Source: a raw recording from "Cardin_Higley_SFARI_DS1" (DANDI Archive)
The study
Widefield calcium imaging of the neocortex in awake, head-fixed mice compares large-scale activity in control, MeCP2 knock-down and MeCP2 overexpression animals. MeCP2 regulates gene expression; its loss causes Rett syndrome and its excess causes MECP2 duplication syndrome.

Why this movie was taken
It is one recording of many, an excerpt not chosen for its content, from a control male (mouse 03) of the CRISPR MeCP2 study. Dorsal neocortex, both hemispheres, from above; GCaMP (470 nm excitation) brightens with pooled activity of many cells per pixel, blood-flow corrected by the authors. Left: fluorescence, fixed contrast. Right: dF/F against each pixel's clip mean, -2.7% (black) to +5.1% (white), smoothed. Changes along the midline and rear veins are likely residual blood signal; mottling is noise. 200 frames, 0 to 59.7 s, about 0.3 s apart, each averaging 3 raw frames; every 4th line used, enlarged by interpolation. No motion or bleaching correction was added; orientation may be rotated or mirrored; scale not recorded. No stimulus is listed. Wheel running was recorded in about the first 8 s (2-s means up to 19 cm/s), then almost none; face movement was highest at 0-8 s, with a smaller rise at 28-32 s.

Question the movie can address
How does fluorescence vary across the dorsal cortex over this minute, and does it relate to running or face movement?

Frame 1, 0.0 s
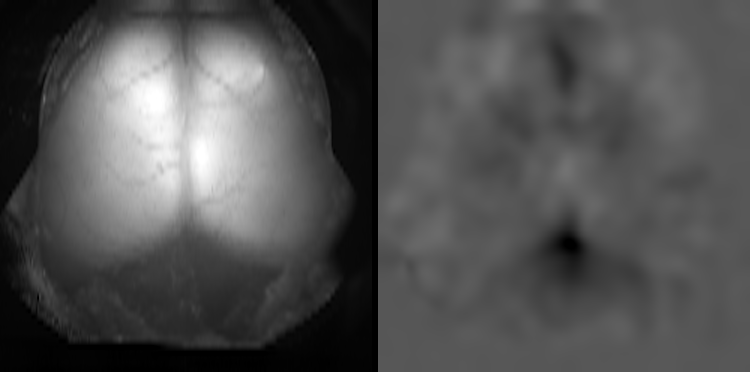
The dorsal neocortex lies exposed to view as two hemispheres, frontal areas probably toward the narrower end and visual areas toward the end where the hemispheres diverge, with cerebellum or midbrain behind. Calcium enters neurons when they fire, so GCaMP brightness at each point pools spiking cells, dendrites and incoming axons. Callosal fibres and shared thalamic and neuromodulatory input normally make the two sides rise and fall together. In other mouse work, acetylcholine and noradrenaline axons across dorsal cortex become more active with facial movement, running and arousal [PMC10238096]. This control animal, with no MeCP2 manipulation, offers a baseline for asking how strongly such coupling appears over one minute.

The mouse's face is already moving strongly, but the wheel averages only about 1 cm/s over the first 2 s, so sustained running has hardly begun. The cortex shows no widespread surge: most of both hemispheres sits near its clip-mean fluorescence. Faint paired patches beside the midline in central and frontal cortex lie slightly below that mean, and anterolateral and posterior medial cortex slightly above, too weak in one frame to separate from noise. The strongest dip, where the midline meets the rear veins, probably reflects residual blood absorption rather than silenced neurons. The uneven raw brightness reflects expression, illumination and vessels as well as activity.

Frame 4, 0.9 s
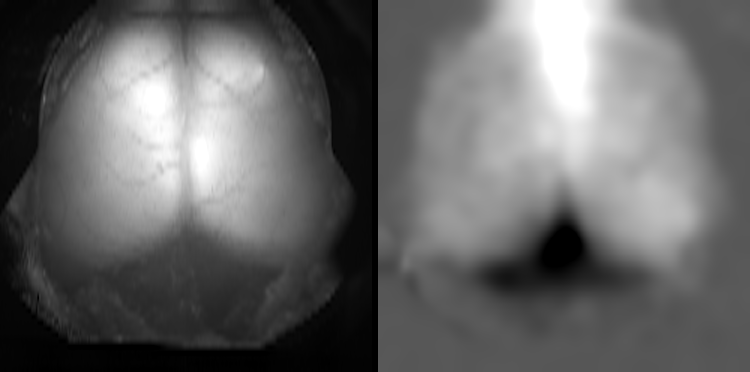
Large populations of neurons in both hemispheres are probably becoming active together. Cortical GCaMP climbs over the first 0.6 s, more in posterior cortex and beside the midline (probably visual and retrosplenial areas) than in frontal cortex, and by 0.9 s nearly all dorsal cortex is roughly 2-3% above its mean. The rise is broadly bilateral, with posterolateral cortex stronger on one side. Face movement is already high while the wheel averages only about 1 cm/s over the first 2 s, so arousal, facial movement or preparation to run are better candidate drivers than sustained running. In other mouse work whisker movement often starts before walking [PMC10238096]. One rise cannot establish the link.

The abrupt last step needs caution. Within about 0.3 s the frontal midline saturates bright while the rear venous junction darkens sharply. Such opposite changes along the large midline veins suggest shifts in blood volume, imperfectly corrected, rather than neurons; in other mice the large midline veins lose haemoglobin early as locomotion begins [PMC11931294]. The same error may inflate part of the cortical step, though the earlier rise came before it, while the rear dip was weakening.

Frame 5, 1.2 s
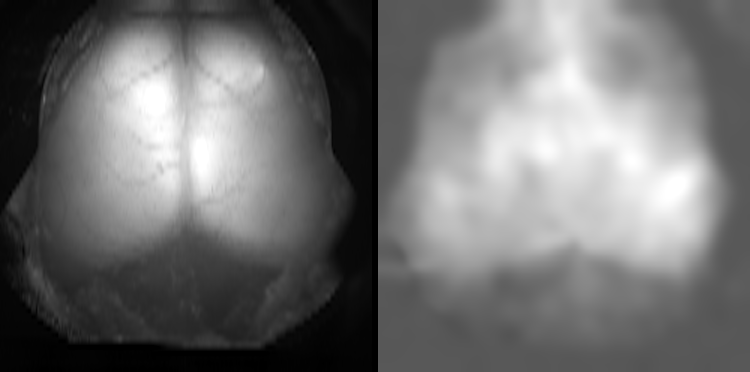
Neurons across central and posterior cortex probably raise their shared activity further. GCaMP climbs from roughly 2-3% above the mean to about 3-5% within 0.3 s, while the frontal midline becomes less saturated and the venous junction swings from its deep dip to about 3% above its mean. The junction and cortex now rise in the same step, so residual blood signal could add to the increase. In mice expressing plain GFP, blood changes alone raised visual-cortex fluorescence by about 1% at locomotion onset [PMC12119086]; a corrected rise of 3-5% with sharp regional pattern is harder to explain without calcium.

The activity is becoming regional. Paired patches flank the midline in central cortex, perhaps in limb or trunk sensorimotor or parietal areas, and both posterolateral cortices brighten. The side that was stronger at 0.9 s still leads, with its peak now farther lateral and forward, perhaps beyond primary visual cortex. Anterolateral cortex lags. Mirror-image patches fit callosal or shared thalamic drive. Face movement is high while running has barely registered on the wheel, so this surge need not depend on limb feedback from sustained running, although movement beginning within this 2-s mean could contribute.

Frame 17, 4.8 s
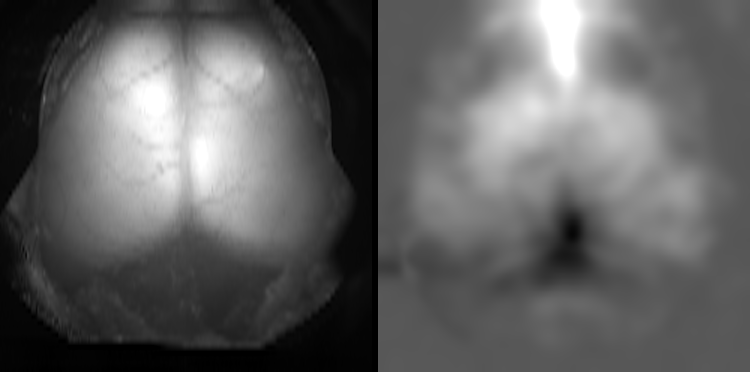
Cortical populations peak, then reorganise as sustained running appears on the wheel. At 1.5 s the first surge reaches its height, about 4-4.5% above the mean in central and medial cortex, with a lateral part of posterior cortex saturating on one side. By 1.8 s GCaMP has fallen across most of both hemispheres, that lateral focus fading last. A second rise is concentrated in paired central territories, probably limb and trunk sensorimotor cortex, which reach about 4-5% at 2.4-3.0 s and ease to about 3% by 4.8 s. Anterolateral cortex stays much weaker. Wheel speed now averages 17-19 cm/s, so limb movement and its sensory feedback could sustain this pattern.

More posterior cortex, probably visual, rises at 3.6-4.2 s on the side that led before, then weakens. Its position and timing differ from the first lateral focus, suggesting another regional input on top of shared arousal drive.

The venous junction is very bright at 1.5-2.1 s and below its mean from 3.6 s, which is probably vascular and may inflate medial cortex at the peak. The frontal midline saturates from 2.4 s and stays saturated while central cortex eases, so it does not simply mirror the central response. With running and face movement both high, neither can be singled out.

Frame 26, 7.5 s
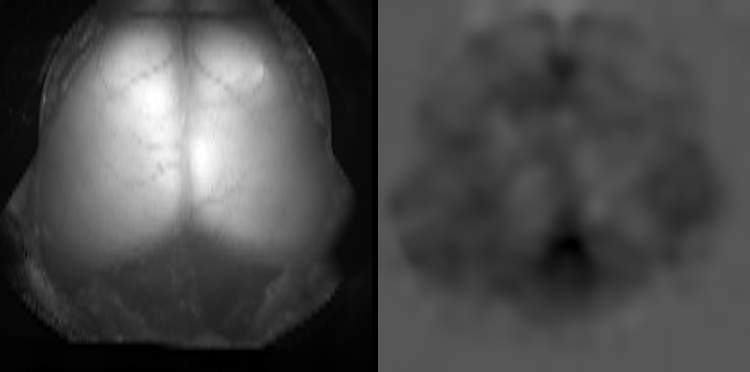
Cortical populations give one more focused burst, then lose their shared elevation as the running bout nears its end. Paired central territories, probably limb sensorimotor cortex, stay near 3% above the mean at 5.1-5.4 s while posterior medial cortex falls to about 0.5%. Both then climb, central cortex to 4-4.6% at 5.7-6.0 s and posterior medial cortex to about 3%, while anterolateral cortex stays far weaker. By 6.6 s the activity is broader and posterior regions join in. GCaMP then collapses across both hemispheres, to about 1% or less by 7.2 s and roughly 0.5-1% below the mean by 7.5 s, with a small patch beside the midline fading late. Neurons probably lose motor, sensory and arousal drive together, and calcium is cleared within a second.

The frontal midline signal disappears in the same steps, so vessels changing calibre may exaggerate the fall; the vessel pattern itself does not shift measurably. The posterior medial dip and recovery also follow the venous junction and may be partly blood. The compact, mirror-image central foci are harder to explain by large veins. This timing fits a link to behaviour, but running and face movement still overlap, and 2-s means cannot order the events.

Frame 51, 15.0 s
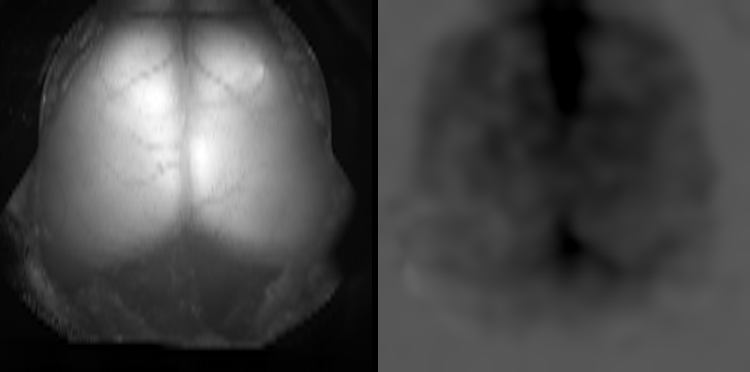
With running over, cortical populations drop into a deep trough and then stay in a low, fluctuating state broken by brief pulses. GCaMP reaches about 2% below the mean in much of cortex at 8.4 s, the lowest of the clip so far, and below the display's -2.7% limit along the medial strip. By 9.6 s paired patches flanking the posterior midline, probably retrosplenial or medial parietal cortex, rebound to about 1.5-2% above the mean, and the pulse is nearly gone by 9.9 s. Cortex sinks again to about 1.5-2% below at 10.2-12.0 s, rises slightly above the mean at 13.2 s, and is low at 15.0 s. Both sides move together, which fits shared thalamic or neuromodulatory drive. The mean includes the running surges, so values below it need not signify active inhibition.

The regional pattern also partly reverses. Paired central territories, probably sensorimotor, are relatively low from 9.9 s, while anterolateral cortex, weak during running, stays closer to the mean for much of 10.5-13.8 s. Less limb movement and sensory feedback could explain this, although face movement also left its peak.

The frontal midline and venous junction stay very dark through most of this period, so residual blood signal may deepen the troughs. The 9.6 s pulse rises off the midline while those veins remain dark, making neurons more likely there.

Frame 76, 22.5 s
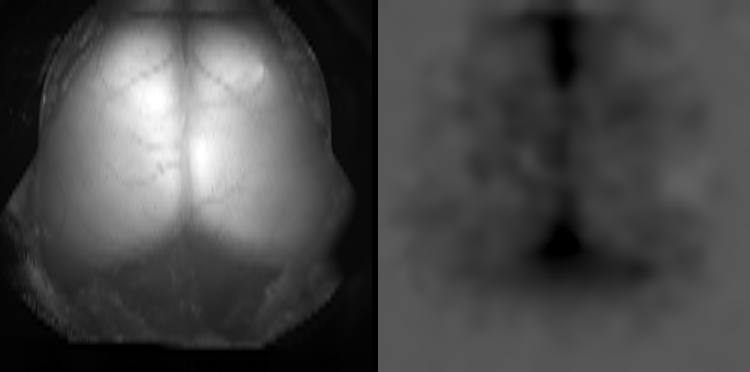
Without running, cortical populations keep fluctuating within a low range, and frontal and central areas do not always move together. Anterolateral frontal cortex is about 1.5% low at 15.3 s, rises to slightly above the mean at 15.9 s and remains only slightly low at 16.2 s, while central, probably sensorimotor, and posterior medial cortex sit about 1.5% below. At 17.7-18.0 s posterior medial cortex briefly pulses from almost 2% below to about 0.5% above the mean, with frontal areas also recovering. By 18.3-18.6 s central and medial cortex are low again while frontal areas stay close to the mean. At 20.1 s activity drops on both sides, most in frontal cortex. By 22.5 s central cortex is about 1% low and lateral cortex closer to the mean.

These bilateral swings over a second or two fit spontaneous thalamocortical or neuromodulatory fluctuation in a quiet, awake animal. Recorded running cannot explain them, though small face movements might contribute. The frontal midline and venous junction darken and widen at 20.1 s, so residual blood signal probably deepens the frontal drop. The frontal-central contrast at 16.2-18.6 s is mirrored across the hemispheres and lies beyond the midline vessels, making regional neuronal activity more plausible there.

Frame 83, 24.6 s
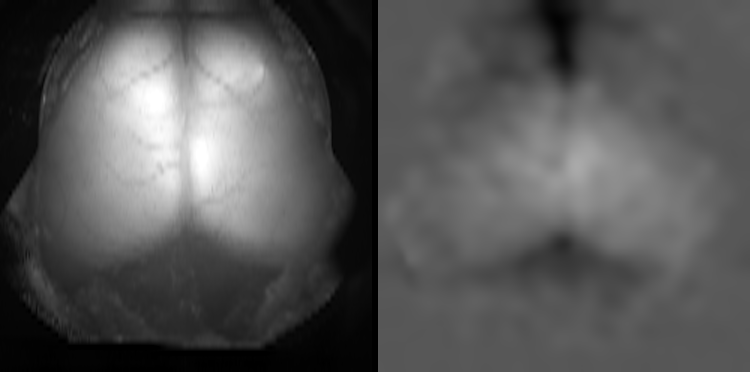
Cortical populations break out of the low state with a brief surge that seems to pass from front and side toward the middle and back. GCaMP stays about 1% below the mean until 23.4 s. By 24.0 s paired anterolateral frontal areas, possibly orofacial motor or sensory cortex, rise slightly above the mean while medial cortex is still low. Most cortex nears the mean at 24.3 s. At 24.6 s central and posterior cortex, probably parietal and retrosplenial, reach about 1-2.5%, as frontal areas slip back.

This order fits a travelling wave carried by corticocortical connections, but staggered thalamic input could produce it too, and one event at this sampling cannot decide. The surge spans both hemispheres while the frontal midline stays dark, so neurons explain it better than blood does, though the weakening venous dip may add to the midline peak. It comes without running and before the 28-32 s face-movement rise, so broad activation does not require either.

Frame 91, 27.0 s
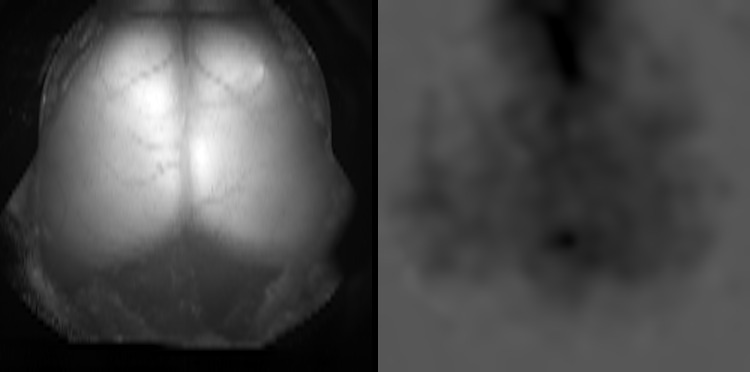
Medial cortical populations sustain the surge longest and fire a second pulse before the whole cortex falls back to its low state. By 24.9 s GCaMP has receded toward the mean in lateral and frontal areas, leaving a band beside the midline, probably retrosplenial cortex. At 25.5 s that band climbs again to about 2-2.5%, with posterolateral cortex, probably visual, rising to about 1-1.5% on both sides. Retrosplenial and visual areas are densely interconnected in mice, so they may be reactivating each other, though shared thalamic input would do the same. No front-to-back order is resolved in this second pulse, so the travelling wave suggested earlier remains unconfirmed.

The paired bands fade through 25.8-26.1 s, most cortex nears the mean by 26.7 s, and at 27.0 s central and posterior areas sit about 1% below it. The frontal midline lightens during the pulse and darkens with the last drop, so residual blood signal may exaggerate both. With almost no running, and before the 28-32 s face-movement rise, this again looks internally generated.

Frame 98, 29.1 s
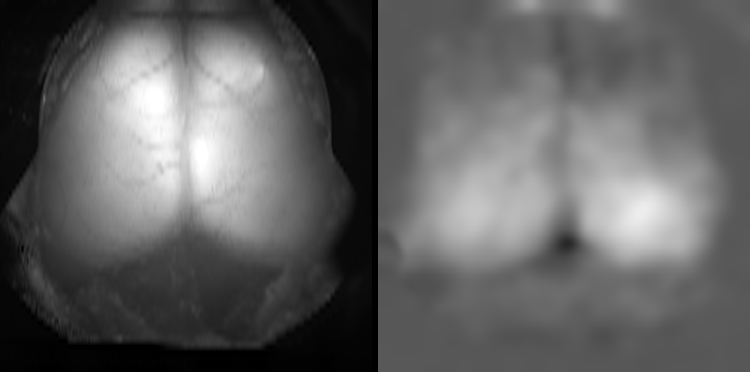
Cortical populations swing from their low state into a strong two-step activation, first central, then posterior, as the modest face-movement rise begins. GCaMP dips to about 1.5-2% below the mean at 27.6-27.9 s, deepest in frontal cortex. By 28.2 s paired central territories, probably sensorimotor, recover to the mean while frontal cortex stays low. They reach about 1-2% at 28.5 s, more on one side, and ease by 28.8 s. Posterior cortex, probably visual and parietal, then climbs within one frame to about 3%, with one posterolateral focus near 4.5%.

Facial motor and sensory signals or an arousal pulse could drive this with the wheel almost still (about 1 cm/s on average), although 2-s means cannot show whether movement came first. The separate posterior step suggests additional visual-area or thalamic input, perhaps linked to eye movement, more than simple spread from central cortex. Widening dark veins probably exaggerate the initial dip, but the midline and venous junction remain relatively dark during the surge, favouring neuronal calcium. This activation starts in central cortex while frontal cortex is at its lowest, so a frontal lead is not a general rule.

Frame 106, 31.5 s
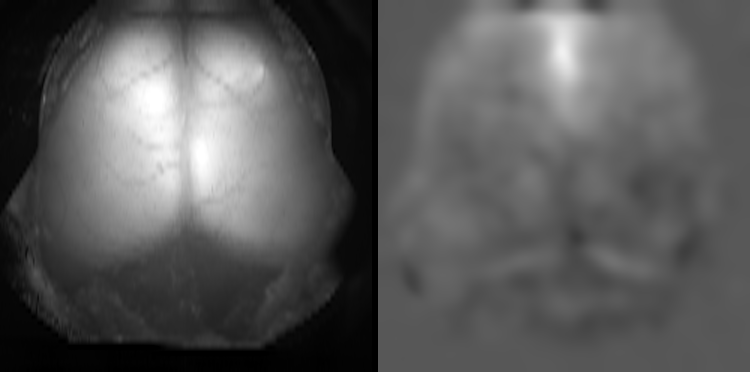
Posterior cortical populations, probably visual, peak and relax within about half a second, and activity then passes to frontal cortex. At 29.4 s GCaMP exceeds 5% above the mean in one posterolateral region and reaches about 4-4.5% in its partner; the stronger side is still near 5% at 29.7 s. By 30.0 s they have fallen to about 3% and 2%, with central cortex near 2.5%. Anterolateral frontal cortex keeps climbing, to about 2-2.5% at 30.6-30.9 s, its highest level since running ended. It drains last: posterior cortex is at or below 1% by 31.2 s and near the mean by 31.5 s, while frontal cortex is still about 1% up.

A brief visual or thalamic volley followed by slower frontal recruitment, perhaps by orofacial or arousal signals, could explain the two time courses. The timing fits the face-movement rise with the wheel almost still, but 2-s means cannot show which came first.

The frontal midline saturates and the venous junction darkens most after the posterior peak, so neurons better explain that peak. This vessel pattern resembles parts of the running period and may reflect arousal-linked blood changes that inflate the later frontal plateau.

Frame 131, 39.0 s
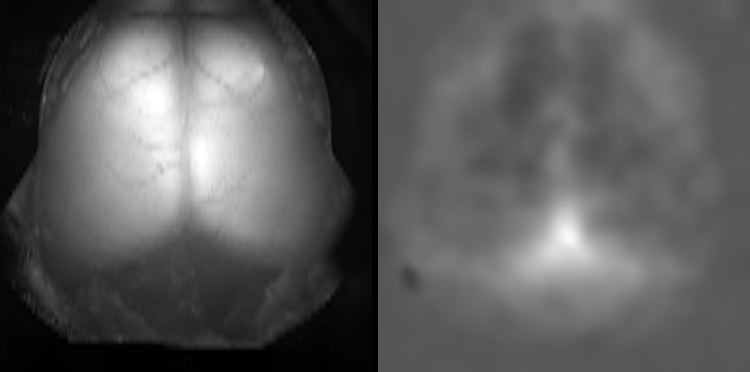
Cortical populations sink back into their low, fluctuating state once the face-movement rise has passed. One posterolateral territory, the leader at 29.4 s, dips first, to about 1% below the mean at 32.1-32.4 s. GCaMP then falls across both hemispheres by 33.9 s and reaches about 1-1.5% below the mean in central and medial cortex at 35.1-35.7 s. A small upswing follows at 36.0-36.6 s: medial cortex briefly reaches about 0.5-1% above the mean and paired anterolateral areas about 0.5%, with central cortex still slightly low. Most areas are low again at 37.8-38.4 s and recover by 38.7-39.0 s. The frontal-central contrast repeats that of 16.2-18.6 s, again without running, so it is probably a recurring mode of quiet-state activity, perhaps from separate thalamic inputs.

The venous junction does not build up smoothly. It jumps from near its mean to about 3-4% at 36.0-36.3 s as medial cortex rises, drops to about 1% at 38.1-38.4 s, and leaps back to about 4-4.5% by 38.7-39.0 s, spreading along the rear veins. It shares the timing of cortical steps on top of a brighter baseline, so residual blood signal or a correction error probably lifts adjoining posterior medial cortex and may contribute to both recoveries.

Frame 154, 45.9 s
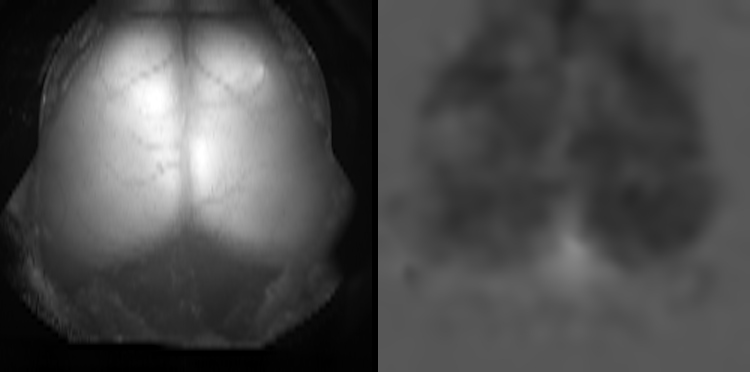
Cortical populations twice break weakly from the low state, during a small face-movement rise without running (2-s means of 41-44 over 40-44 s, against 29-35 in the preceding 8 s). At 40.2 s GCaMP is about 1% above the mean in central and posterior cortex and 2% in posterior medial cortex on both sides, while frontal cortex stays near the mean. By 41.4 s frontal and central cortex are about 1% below. At 42.6 s most areas are near the mean with anterolateral frontal areas slightly ahead. Cortex dips at 42.9 s, then jumps within 0.3 s to about 1.3% in central and 2% in medial cortex, which hold through 43.5-43.8 s in paired patches beside the midline, probably medial sensorimotor, parietal or retrosplenial. It returns to the mean at 44.1 s, and by 44.7-45.9 s both hemispheres are low again, frontal areas first and posterior areas following. Facial movement or arousal could contribute, as could spontaneous thalamocortical fluctuation; 2-s means cannot assign either pulse.

The venous junction again rises and falls with cortex, saturating at 40.2 and 43.5 s and fading to about 1% by 45.9 s. Tissue behind the cortex gains about 2-2.5% at both peaks, so shared blood signal probably inflates both, although the paired patches at 43.5 s lie off the midline and look more neuronal.

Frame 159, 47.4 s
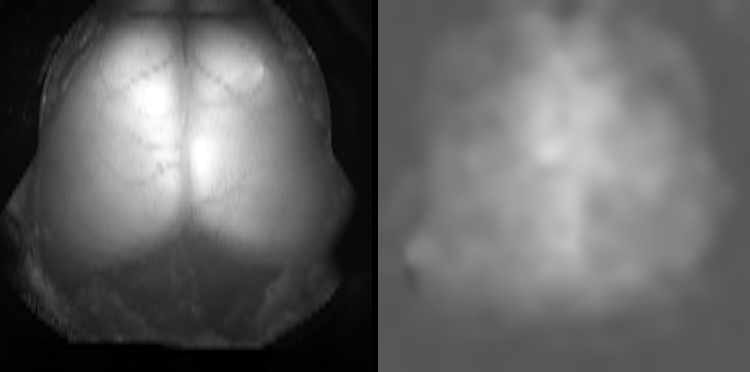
Cortical populations leave the low state gradually, then activate abruptly along the middle of both hemispheres. GCaMP is still about 1% below the mean at 46.2 s. Frontal cortex recovers slightly earlier at 46.5-46.8 s, mainly on one side and by only about half a percent, and most cortex nears the mean at 47.1 s. Within the next 0.3 s medial cortex, probably sensorimotor, parietal and retrosplenial, climbs to about 2.5-3%, with one focus beside the midline near 4% and lateral cortex only about 1-1.5% up. This weakly resembles the frontal lead and medial peak of 24.0-24.6 s, so a recurring spontaneous mode, carried by corticocortical or thalamic drive, is possible. No running is recorded, and mean face movement stays within its quiet range.

The last step is partly suspect because the midline and tissue behind the cortex brighten too, as residual blood signal or a shared correction error would make them. The vessel pattern does not shift measurably, so sideways brain movement is an unlikely cause, though a focus change could escape notice. The off-midline focus is harder to attribute to midline veins, but it has no clear mirror-image partner.

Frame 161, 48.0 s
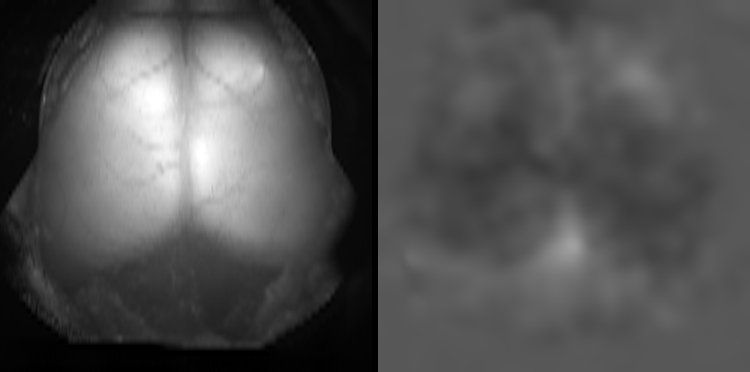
Cortical populations do not sustain the medial activation. By 47.7 s GCaMP has fallen from 1-2% to near the mean in lateral and central cortex, while posterior medial cortex keeps about half its peak, at 1-1.5%; by 48.0 s most of both hemispheres is about 0.5% below the mean. Firing probably stopped abruptly. Losing most of the central elevation within 0.3 s is fast for calcium clearance and indicator decay, so a blood or correction error shared across the field may have sharpened the event. Similar drops occurred at 9.9 s and 44.1 s, and the vessels do not shift measurably here, so brief sideways brain movement is an unlikely cause.

Anterolateral frontal cortex resists the second drop, staying about 1% above the mean on one side and near the mean on the other, so the recurring frontal-central contrast of quiet wakefulness probably returns, though lopsidedly. The venous junction eases from about 3% to 1.5-2% and remains above neighbouring cortex, which favours residual blood signal over retrosplenial firing there. No running accounts for the change, and face movement does not rise.

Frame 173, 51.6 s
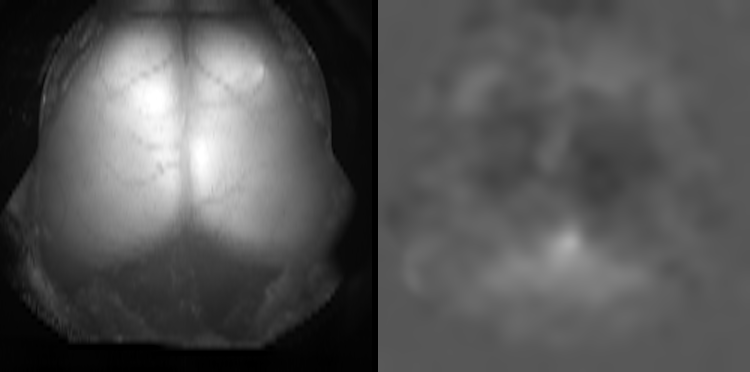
Cortical populations sink deeper into the low state, break from it once in the middle of the cortex, and later recover at the front. GCaMP is about 0.5-1% below the mean across both hemispheres at 48.6 s and lower at 48.9-49.2 s. At 49.8 s the deepest trough, about 1.5-2% below in places, lies in anterolateral frontal cortex on both sides, so the frontal resistance at 48.0 s was brief. At 50.1 s central and medial cortex jump to about 1% above the mean on both sides while frontal cortex is still slightly low, and by 50.4 s the pulse has gone. After a slightly low state at 51.0-51.3 s, anterolateral frontal areas edge above the mean at 51.6 s, with paired central territories, probably sensorimotor, still slightly below.

The 50.1 s pulse runs opposite to a frontal lead, so the front does not consistently set off medial activation. The frontal-central contrast at 51.6 s still fits a frontal thalamocortical network cycling partly independently of sensorimotor cortex. No running accompanies either change, and face movement stays in its quiet range. The venous junction stays about 1-2% up through the trough and jumps to 3% with the 50.1 s pulse, as tissue behind the cortex also brightens, so residual blood signal probably adds to that pulse.

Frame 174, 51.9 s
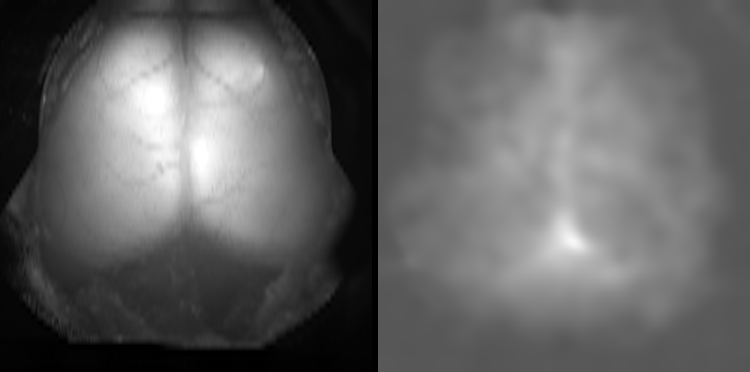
Cortical populations switch from the low state, in which frontal areas were slightly ahead, to a broad activation that is strongest toward the middle. Within 0.3 s, GCaMP in the paired central territories, probably sensorimotor, climbs from slightly below the mean to about 2% above it, with small, roughly mirror-image patches slightly higher. Posterior cortex reaches about 1.5% and posterior medial cortex about 2%, and anterolateral frontal cortex, ahead a moment ago, now lags at about 0.5-1%. The order resembles 24.0-24.6 s, but the 50.1 s pulse had the opposite one, so a recurring frontal-to-medial sequence is only a possibility. Thalamic, corticocortical or shared arousal input could each produce this event; no running or clear face-movement rise is recorded here.

The size of the step is less certain. The midline brightens along its whole length, the venous junction gains more than 2%, and tissue behind the cortex rises too, so residual blood signal probably adds to it; the vessels show no measurable sideways shift. The paired patches beyond the midline are the better evidence for neuronal firing, though they barely exceed their surroundings.

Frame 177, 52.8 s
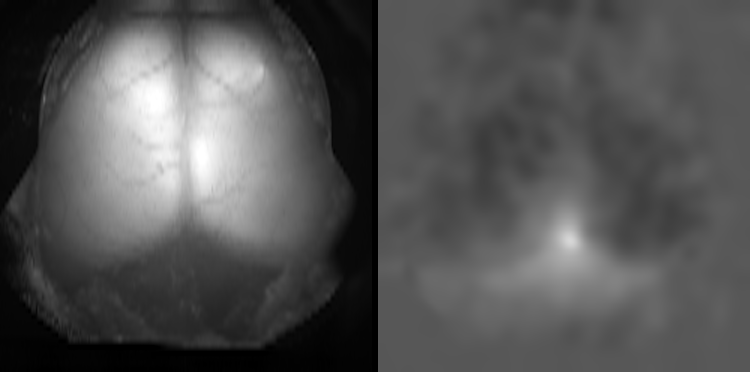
Cortical populations let the broad activation decay within a second and return to the low state. At 52.2 s GCaMP has eased to about 1% in central and posterolateral cortex, while posterior medial cortex, probably retrosplenial, holds near 2%. Most of both hemispheres then drops to near the mean within one frame, at 52.5 s, and central and lateral territories are about 0.5% below by 52.8 s. Firing easing while calcium is cleared fits the early decay; the main drop is almost as abrupt as at 47.7 s, so a shared blood or correction error may sharpen it too. Cortex flanking the posterior midline fades last, still slightly above the mean, and one anterolateral frontal area stays slightly up at 52.5 s before nearing the mean.

The frontal midline dims with cortex, so shared blood signal may have inflated the surge. The venous junction keeps about 3-4% and rear tissue about 1%, however, so the signal there mostly follows blood rather than cortical firing, and it may exaggerate the retrosplenial persistence. No running or clear face-movement rise accompanies this brief event.

